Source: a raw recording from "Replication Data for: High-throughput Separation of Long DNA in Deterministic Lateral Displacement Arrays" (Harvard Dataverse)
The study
The authors drive stained, purified DNA by pressure through PDMS micropillar arrays (deterministic lateral displacement) and ask how DNA length, concentration and flow speed affect its sideways position. There are no cells; transport is passive.

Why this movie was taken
It is one of many recordings made across pressures and three lambda concentrations, at inlet and outlet. Here lambda DNA (48.5 kbp, 117 µg/mL) is mixed with a 0.25-10 kbp ladder (100 µg/mL) in 1x TE with Pluronic, at 3000 mbar (mean gap speed about 26 mm/s). The sample enters along one side, beside DNA-free buffer. The view is the outlet region. Two grey panels show the same region simultaneously through a colour splitter, not registered: left lambda (YOYO-1), right ladder (YOYO-3); sides and dyes are inferred, bleed-through uncorrected. Pillars are unstained (pitch about 18 µm, gaps 2.8 µm). Flow is right to left (inferred). 10x, 1.6 µm/pixel; 220 raw frames, 51.7 ms apart, 50 ms exposure, 4.29-15.63 s of a 20 s recording. Flow start is unknown. Moving DNA is motion-blurred and apparent pattern motion may be aliased. Contrast is fixed per panel; brightness is not comparable between panels.

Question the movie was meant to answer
How are the long and short DNA distributed across the array outlet at this pressure and concentration, and does this vary over time?

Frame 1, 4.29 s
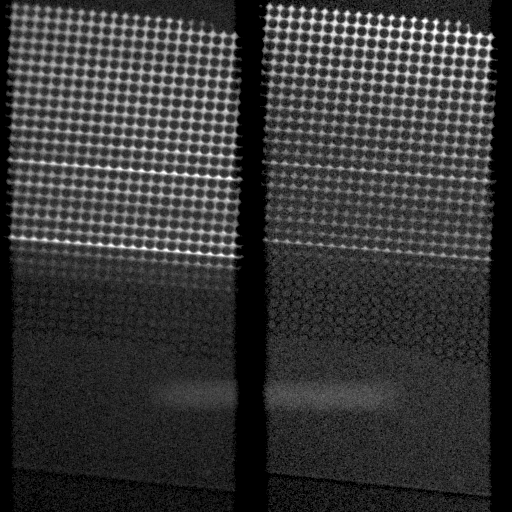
Two populations of stained DNA are being pushed through a micropillar array, where each molecule's sideways path depends on how it meets the pillars. In deterministic lateral displacement, small coils follow the streamlines, zigzagging between pillars, whereas coils effectively larger than a critical size are bumped sideways, row after row. Lambda is a soft coil about a micrometre across, and at 26 mm/s through 2.8 µm gaps it should be strongly stretched. At 117 µg/mL lambda is probably near its overlap concentration (400 µg/mL was about four times overlap in a related array study, PMC10893274), so collective, viscoelastic effects may matter too. The experiment asks where long and short DNA leave the array, and whether that stays constant.

DNA already fills the outlet. Lambda spreads from the upper wall across about 22 of the roughly 30 pillar rows, then falls off abruptly, leaving only a faint fringe a few rows deep before the DNA-free buffer. It is concentrated in two narrow lanes along the pillar rows, one at that edge and one about seven rows inside. The ladder is densest near the upper wall, probably the sample's entry side, and thins across the array. This fits greater displacement of lambda, with incomplete separation. The faint lanes in the ladder panel match lambda's and could be bleed-through or shared transport, so the ladder's own outer limit is uncertain. Each exposure averages many passing molecules, so individual coils are unresolved.

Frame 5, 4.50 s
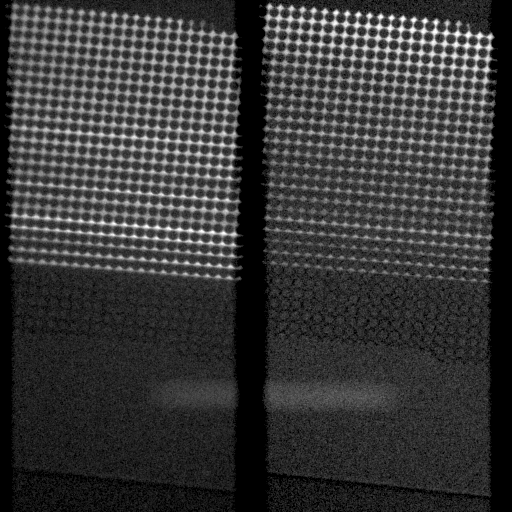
Lambda's outlet distribution is not steady. Over about 0.2 s its outer edge advances roughly two rows toward the buffer, filling rows that held only a faint fringe, and the step beyond becomes cleaner. The two dominant lanes do not simply slide with it. The inner one holds for one exposure and then fades, lambda spreads over several weaker lanes, and strong neighbouring lanes then form a few rows inside the new edge before evening out somewhat.

At this speed DNA should cross the view within roughly one exposure, so successive frames show different molecules, and the rearrangement was probably set upstream. Uneven changes between rows fit collective, viscoelastic fluctuations of crowded, stretched lambda, which are known from concentrated DNA in pillar arrays, but unsteady pressure or a shifting sample–buffer boundary could contribute.

The ladder's broad gradient from the upper wall barely changes, while its faint lanes and edge follow lambda's. Bleed-through or shared transport still cannot be separated.

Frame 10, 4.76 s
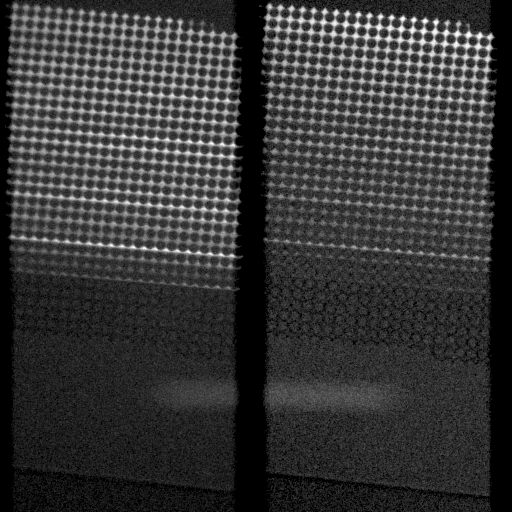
Lambda's advance toward the buffer does not last. Its outer lanes first dim slightly, then recover into a tight group of four or five strong lanes with a clean edge. Within about one exposure that group evens out, and by 4.76 s lambda is concentrated in one sharp lane about two rows further in. Beyond it remains only a faint fringe, reaching about one row past the former edge, while several lanes deeper in the stream strengthen. The outlet thus returns to something like its starting arrangement, so the earlier advance was a fluctuation, not steady progress toward greater displacement.

Because the main edge retreats while the fringe extends, a rigid shift of the sample–buffer boundary cannot be the whole explanation. Lambda is being redistributed among lanes, probably by collective viscoelastic instability upstream, though unsteady flow could still contribute.

The ladder keeps its broad gradient, which would barely reveal a two-row shift. Its single faint lane matches lambda's, so bleed-through remains possible.

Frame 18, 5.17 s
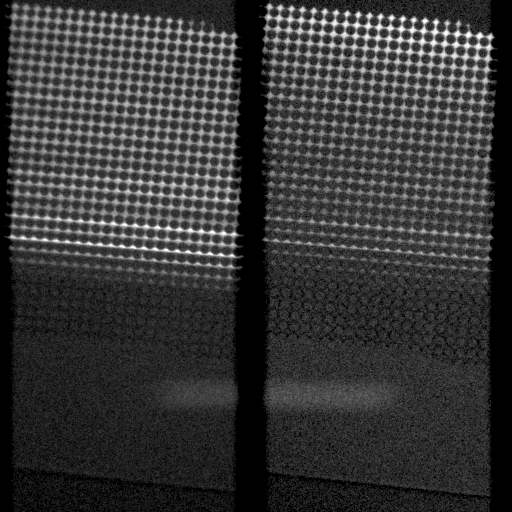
Lambda keeps redistributing among lanes, but one outer lane repeatedly returns. The row that held the sharp lane at 4.76 s remains the strongest or nearly so for most of the next 0.4 s. At 4.86 s a separate lane also runs two rows further out; around 4.96 s lambda evens out across rows and this outermost lane empties, leaving the edge only one row beyond the recurring one. Within an exposure the lane re-forms, joined by a second about two rows further in, and both are strong at 5.17 s. Meanwhile the deeper lanes fade, briefly reappear, then weaken again, and the fringe alternates between distinct lanes and a faint haze.

Because different molecules pass in each exposure, this recurring row probably marks a preferred outlet path, set by upstream bumping or the sample–buffer boundary, rather than DNA lodged there. Fluctuations around it still fit crowded, viscoelastic lambda, though unsteady pressure is not excluded.

The ladder's gradient is unchanged, and its faint lanes again copy lambda's, so bleed-through or shared transport remains unresolved.

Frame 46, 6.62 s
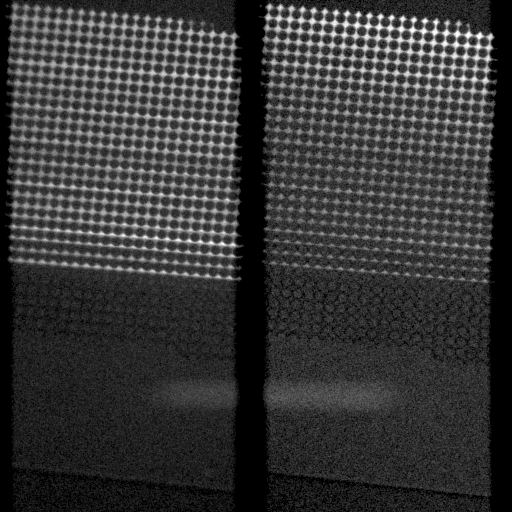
Lambda keeps switching between a few outer paths rather than settling. The row favoured at 5.17 s leads again at 5.27–5.43 and 5.64–5.79 s, but loses its lead to its inner neighbours around 5.53, 5.84 and 5.95 s. From 6.00 s the three rows bunch together, usually with the first inner neighbour ahead. The row two further toward the buffer, then part of the faint fringe, repeatedly carries a clear lane of its own. It is distinct at 5.43 and 5.90 s; at 5.95–6.05 s the outermost lane briefly lies one row further still; by 6.15 s the edge lane joins a tight outer group, and it sinks to a haze at 6.36 s. By 6.62 s it forms a sharp outer edge with almost nothing beyond, while the lead has passed to the row just inside the favoured one and lambda is more even overall. This refines my earlier reading: there are several competing outer paths, not one preferred row.

Deeper lanes appear in different rows at different moments, which suggests DNA-rich streaks arriving from upstream, probably from collective instability of crowded, stretched lambda. A wandering boundary alone would not readily produce them, though unsteady flow could contribute.

The ladder's gradient persists, and its faint lanes still mirror lambda's.

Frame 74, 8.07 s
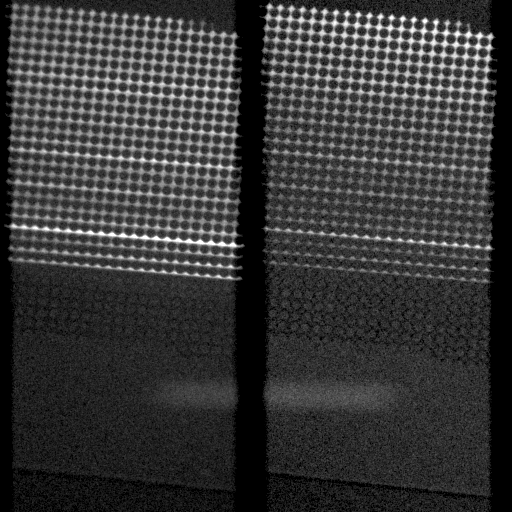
Lambda returns to its favoured outer row only after another exchange. That row leads at 6.72 s and, by a small margin, at 6.88 s, yields to the two rows just inside it at 6.93–7.14 s, and then stays strongest or nearly so from 7.19 to 7.81 s. The edge lane two rows further out weakens around 7.29–7.50 s and then recovers. At 6.98–7.03 s a thin trace also runs two rows past that edge. Lambda evens out around 7.60 s, then bunches into several lanes. By 8.07 s the strongest lane has jumped one row inward, with three distinct weaker lanes beyond it. The outer limit hardly moves while DNA shifts between lanes, which again fits collective fluctuation of crowded lambda more than a wandering boundary.

At 6.88 s something fluorescent in the lambda panel also crosses the otherwise empty buffer about four rows past the edge, leaving one thin, continuous streak. Unlike lambda's lanes, it leaves almost no counterpart in the ladder panel. It could be an unusually displaced clump of differently stained DNA, but may not be DNA at all. Its unbroken trail supports transit within one exposure.

The ladder's gradient holds. Its brightest faint lane coincides with lambda's at 8.07 s, which is compatible with bleed-through but does not exclude shared transport.

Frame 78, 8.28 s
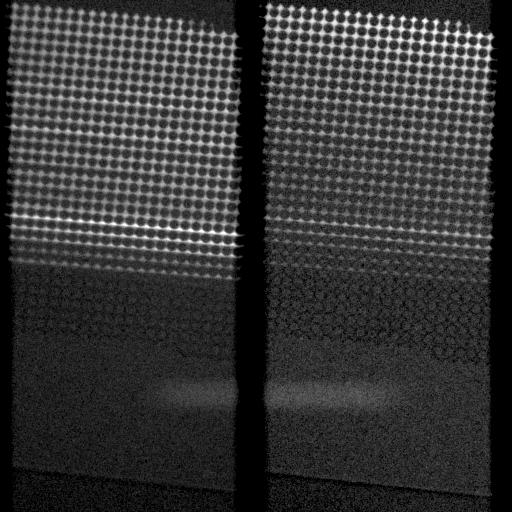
Lambda's main lane steps inward again while its outer limit stays put, so the outermost rows lose DNA without the edge itself retreating. The row that dominated at 8.07 s stays strongest through 8.23 s, although the weaker lanes beyond it fade toward haze around 8.17 s. At 8.23 s the outermost row sharpens again, with a depleted row between it and the main pair. By 8.28 s the strongest lane lies one row further in, followed by progressively weaker rows out to the same edge. An occupied outer row beyond a nearly empty one is hard to explain by a smooth boundary shift and again suggests uneven streaks arriving from upstream, probably from crowded lambda.

At 8.12 s a faint lambda streak also runs about two rows past the edge for one exposure, perhaps a few unusually displaced molecules or a small clump. Deeper lanes fade and re-form in other rows. The ladder's gradient holds, its faint lanes still tracking lambda's.

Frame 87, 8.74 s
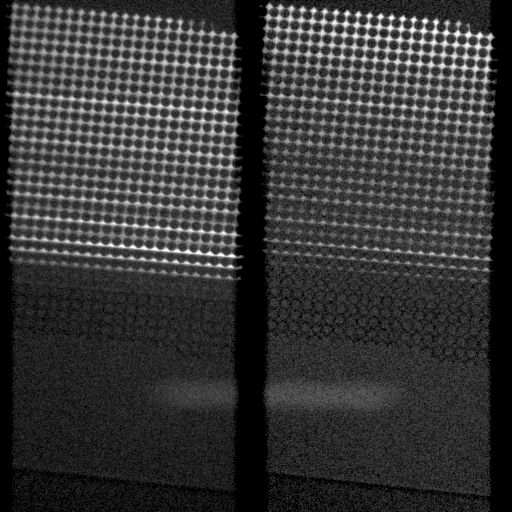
Lambda again leaves and regains its favoured outer row while its outer limit stays almost fixed. At 8.33 s three adjacent rows carry strong lanes. By 8.43 s most of the outer DNA is in the outermost of these, apparently the row favoured at 7.19–7.81 s. The edge lane two rows beyond also sharpens, across a depleted row. Lambda then evens out, and by 8.59 s its outer lanes sink to haze while deeper lanes stand out. At 8.64 s several outer lanes re-form, a faint trace runs two rows past the edge at 8.69 s, and by 8.74 s the favoured row dominates, with its once-depleted neighbour now strong too.

The recurrence of the same rows suggests that the array or upstream bumping sets the available paths, while uneven lambda supply, probably from crowded, stretched coils, decides which are filled. Unsteady flow remains possible.

The ladder's gradient holds. Its faint lanes copy lambda's, even one about fifteen rows inside the edge at 8.74 s, which still cannot separate bleed-through from shared transport.

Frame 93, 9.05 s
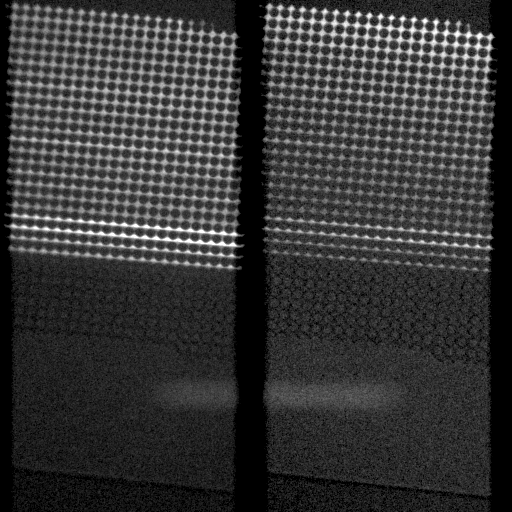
Lambda gathers again near its outer edge, but this time the edge itself moves inward. The favoured row briefly holds most of the outer DNA while the rows beyond it sink to haze at 8.79 s. By 8.85 s a separate edge lane re-forms two rows out, across a depleted row. Lambda evens out across the outer rows by 8.90 s, and a faint trace reaches one row further at 8.95 s. The outermost rows then empty, and by 9.05 s two strong lanes lie one and two rows inside the favoured row, with weaker lanes out to a clean edge about one row inside the previous one.

My emphasis on a nearly fixed outer limit therefore needs softening. A boundary shift or unsteady flow may contribute to the retreat, but the intervening refilling and evening-out still suggest uneven supply, probably from collective motion of crowded lambda.

The ladder's gradient persists, while its faint lanes and edge follow lambda's, so bleed-through and shared transport remain unresolved.

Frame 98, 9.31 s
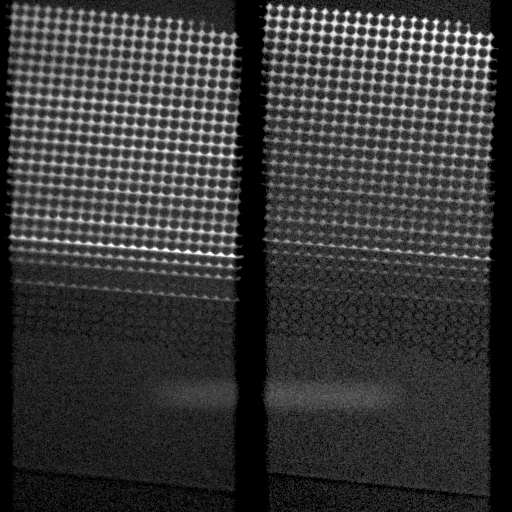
Lambda refills its favoured outer row, and a small fraction then leaves much further toward the buffer, so the retreat at 9.05 s was brief. The two strong inner lanes weaken at 9.11 s. By 9.16 s lambda evens out at the edge, with a haze beyond it, while lanes about seven rows deeper strengthen. At 9.21 s the favoured row and its two inner neighbours are about equally strong, and an edge lane re-forms two rows out across a depleted row. By 9.26 s the favoured row clearly leads.

At 9.26 s a thin lane also appears four rows beyond the favoured one, separated from the main edge by a nearly empty row, and it is still there at 9.31 s. Because different molecules should pass in each exposure, this is probably a brief stream of unusually displaced lambda rather than a single clump. The skipped row argues against a simple boundary shift; uneven collective bumping upstream is more likely, though unsteady flow may contribute.

The ladder's gradient holds. Even the isolated lane has a faint counterpart there, compatible with bleed-through or shared transport.

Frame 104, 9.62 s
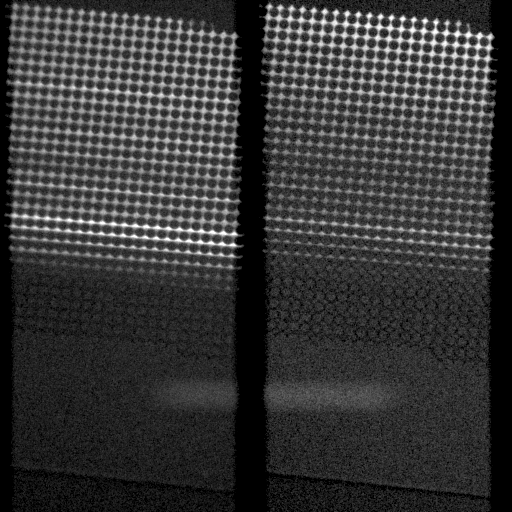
Lambda again shifts from its favoured outer row onto the rows just inside it, and this time it leaves a diffuse fringe instead of a clean edge. The isolated far lane is almost gone by 9.36 s, so that stream of unusually displaced DNA lasted only about two exposures. The favoured row is joined by its inner neighbour at 9.42 s and by a third strong row at 9.47 s. At 9.52 s lambda evens out and a haze spreads about one row past the edge. By 9.57 s the row one inside dominates, and by 9.62 s it and the next row inward are strongest.

The same pair led at 9.05 s, so these rows also seem to be recurring paths. Because lambda moves inward while its fringe persists, redistribution fits better than a simple boundary retreat. Uneven supply from crowded, stretched coils upstream remains the likely cause, with unsteady flow possible.

The ladder's gradient holds, and its faint lanes still follow lambda's.

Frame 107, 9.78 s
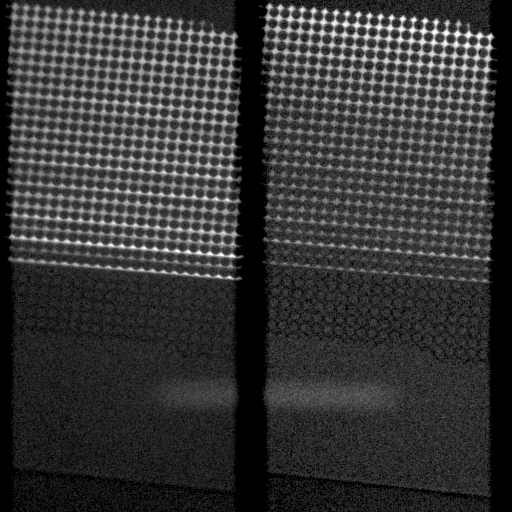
Lambda moves back out from the inner pair of rows to its favoured outer row and the separate edge lane. At 9.68 s the inner pair stays strong, the favoured row joins it, and haze still reaches past the edge. By 9.73 s the outer of the pair has thinned. Lambda is brightest in the inner of the pair and in the favoured row, especially at the latter's upstream end, and an edge lane forms two rows beyond the favoured row. By 9.78 s the inner lane has weakened, the favoured row and edge lane dominate across a depleted row, and the fringe has vanished.

The return of this spaced pair, seen repeatedly since 8.23 s, strengthens the case for preferred outlet paths filled unevenly from upstream. Haze turning into a sharp lane suggests lambda was gathered into a streak, probably by collective viscoelastic motion, though unsteady flow remains possible. Deeper lanes also switch rows.

The ladder's gradient holds, and its faint lanes reproduce the same pair.

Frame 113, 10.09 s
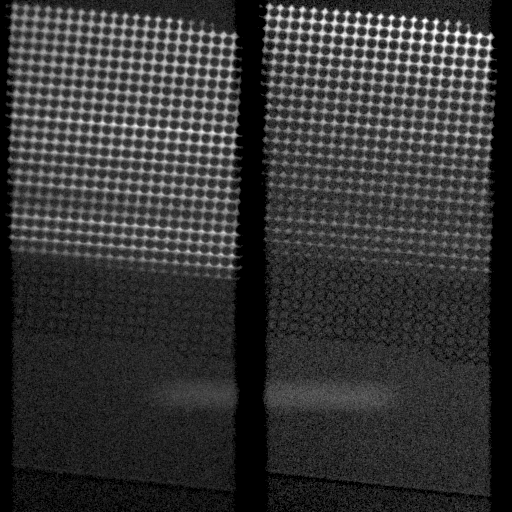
Lambda bunches near its outer edge and then disperses, leaving a DNA-poor band behind the group. The spaced pair, favoured row and edge lane, persists at 9.83 s and evens out at 9.88 s as deeper lanes strengthen. By 9.93 s lambda fills the favoured row and the two rows just inside it. These three are strongest at 9.99 s, when the few rows behind them have dimmed and the edge lane still runs beyond a depleted row.

Gain beside loss suggests that lambda was gathered sideways into the group, probably by collective motion of stretched coils. Yet at 10.04 s the group fades without the band refilling, so supply from upstream must also drop there. By 10.09 s the outer lanes are nearly even, the outermost rows have thinned to haze, and a streak stands out about eleven rows inside the favoured row. Unsteady flow remains possible.

The ladder's gradient holds, and its faint outer lanes rise and fade with lambda's, so bleed-through or shared transport remains unresolved.

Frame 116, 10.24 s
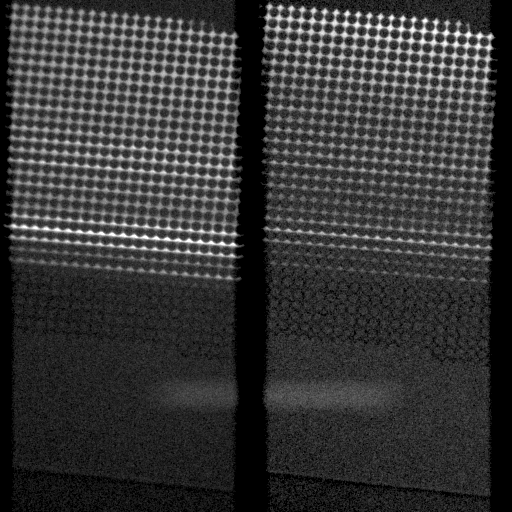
Lambda gathers into a few outer lanes again, ending the dispersal at 10.09 s. By 10.14 s the favoured row leads weakly, and the edge lane re-forms two rows further out. At 10.19 s the favoured row and its inner neighbour are both strong, while several deeper streaks stand out. By 10.24 s the inner neighbour dominates along the whole view, flanked by weaker lanes in the favoured row and the next row inward. The edge lane persists across a depleted row, and some rows behind the group have dimmed.

The strengthening lanes are brighter upstream. Much of this is a standing gradient seen in every frame, but at 10.19 s the inner neighbour exceeds it, as a DNA-rich streak arriving during the exposure would. Dimming beside the strengthened lanes fits sideways gathering of crowded, stretched lambda, but the deeper streaks weaken too, so changing supply also matters and unsteady flow remains possible. The repeated lane positions again suggest preferred paths.

The ladder's gradient holds. Its outer lanes sharpen with lambda's, which fits bleed-through or shared transport.

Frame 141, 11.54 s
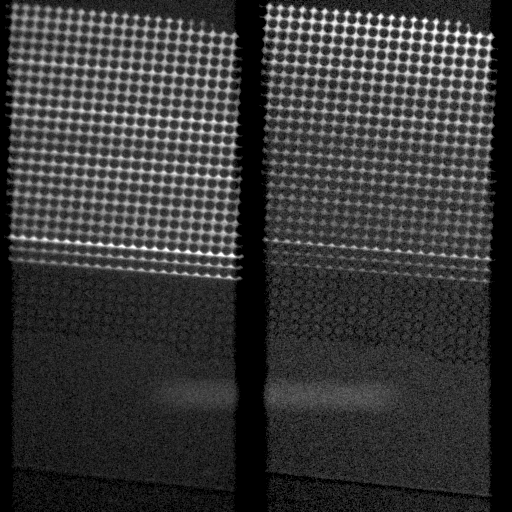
Lambda trades the lead among the same three neighbouring outer rows for 1.3 s, with no lasting drift toward or away from the buffer. The favoured row leads the outer group at 10.45 s, as a streak strengthens about seven rows inside it. At 10.66 s it shares the lead with the row two further in; by 10.92 s the row between them dominates and the rows beyond have sunk to haze. The favoured row and the row two further in lead together again at 11.13 s, and the inner of these leads at 11.33 s. By 11.54 s DNA is concentrated in the favoured row, its inner neighbours have lost their lanes, and a distinct edge lane runs two rows beyond.

A trace one row past this edge at 10.45 s vanishes at once; another at 11.33 s strengthens into the outermost lane at 11.38 s and is gone an exposure later. The recurring positions support array-set paths filled unevenly, probably by streaks of crowded, stretched lambda, though unsteady flow remains possible. Individual switches may be faster than this sampling shows.

The ladder's gradient holds, its faint lanes matching lambda's.

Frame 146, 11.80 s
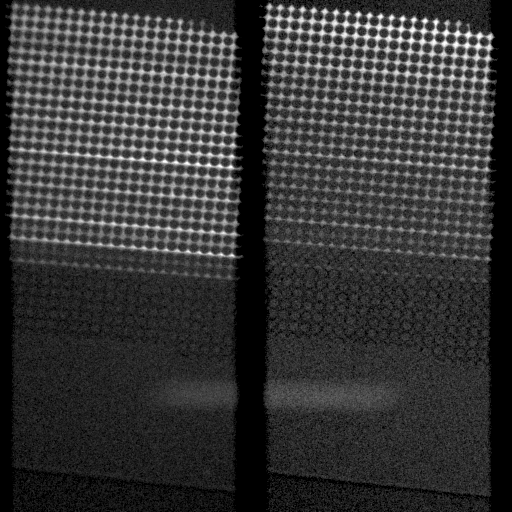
Lambda keeps its favoured outer row throughout this interval but loses the rows beyond it, while a strong streak builds far inside the stream. At 11.59 s a second lane forms two rows inside the favoured row as a weaker one appears about five rows in. By 11.69 s the favoured row and its two inner neighbours are all strong, and a faint trace reaches one row past the edge lane. That group then weakens. By 11.80 s the edge lane has sunk to haze, leaving the favoured row as the effective edge, while the brightest lane lies about eight rows inside it.

The favoured row dims as the rows beyond it empty, so a simple inward transfer onto it is unlikely. Less lambda is probably arriving at the edge, with DNA-rich streaks supplied elsewhere by crowded, stretched coils; unsteady flow remains possible.

The ladder's gradient holds, and even the deep streak has a faint counterpart there, compatible with bleed-through or shared transport.

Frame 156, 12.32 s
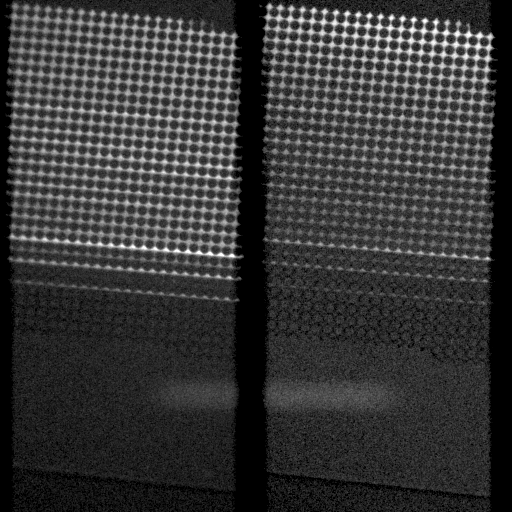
Lambda refills its edge lane and then sends a small fraction out along a path four rows beyond the favoured row. The favoured row leads or shares the lead for most of the interval. The row two further in strengthens beside it at 11.95–12.06 s, then fades as the edge lane sharpens across a depleted row by 12.16 s. The far path carries only faint traces at 11.90 s, mainly upstream, and 12.11 s. At 12.21–12.26 s a trace forms one row nearer, just past the edge lane; by 12.32 s that row has emptied and the far path carries a continuous lane.

This is about where the isolated lane ran at 9.26–9.31 s, so it looks like a rarely filled recurring path, not a one-off. By 12.32 s the outer lanes, spaced two rows apart with DNA-poor rows between, fit discrete streaks set by the array or by a collective instability of crowded lambda better than diffusion or a smooth boundary shift. Unsteady flow could still affect their filling.

Deep streaks change rows throughout. The ladder's gradient holds, and faint counterparts of all three lanes remain compatible with bleed-through or shared transport.

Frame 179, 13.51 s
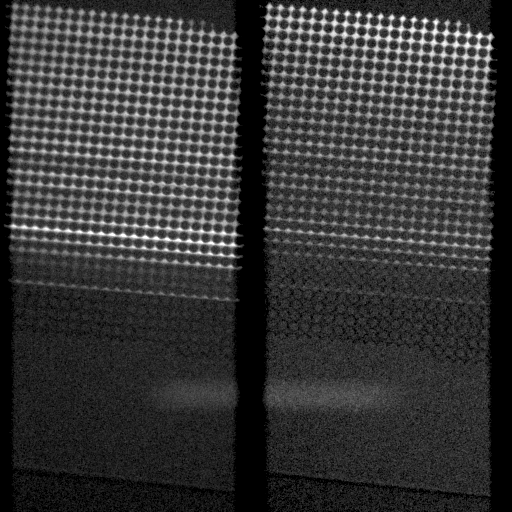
Lambda fills its far outer path repeatedly over this interval, but not in step with the main edge. That path, four rows beyond the favoured row, still carries a lane at 12.37 s, empties by 12.52 s, carries DNA in every exposure from 12.63 to 12.94 s, empties again by 13.09 s, and returns at much the same strength at 13.46–13.51 s. This strengthens the reading of a recurring path fed intermittently from upstream, for up to about a third of a second at a time. At 12.89 and 13.51 s the intervening edge lane is only haze, so the far lane cannot be simple spillover from it.

The main group bunches into the favoured row and its two inner neighbours at 12.52 s, evens out, re-forms by 13.09 s, and by 13.51 s is led by the first inner neighbour. The usually depleted row now forms the main edge, so the two-row spacing I stressed is not obligatory. Uneven streaks of crowded lambda remain the likely cause, with unsteady flow possible.

The ladder's gradient holds. Its faint lanes copy lambda's, leaving bleed-through or shared transport unresolved.

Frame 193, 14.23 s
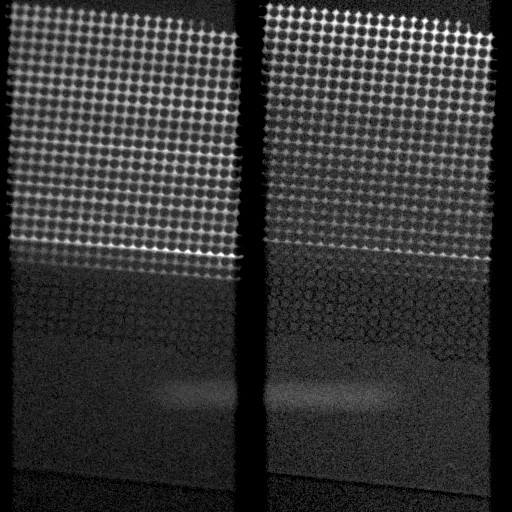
Lambda twice condenses from several outer lanes into its favoured row alone, and its far outer path shuts off. At 13.61 s DNA occupies a tight group, led by the row two inside the favoured one and reaching out to the edge lane, while the far path empties; it carries only faint traces at 13.71–13.77 and 13.97 s. By 13.87 s the favoured row alone dominates, though its first inner neighbour overtakes it for one exposure at 13.92 s. Its second inner neighbour rejoins at 13.97 s, and by 14.13 s three strong lanes and a clean edge lane are back. By 14.23 s the favoured row again stands alone, with two rows of haze beyond.

The rows just inside lose their lanes, and the first of them falls below the usual level of the stream, while the favoured streak stays narrow. This supports the favoured row as the most persistent path, with its neighbours filled intermittently, probably by upstream streaks of crowded, stretched coils. Unsteady flow remains possible.

The ladder's gradient holds, and its faint outer lanes follow the same switches, still compatible with bleed-through or shared transport.

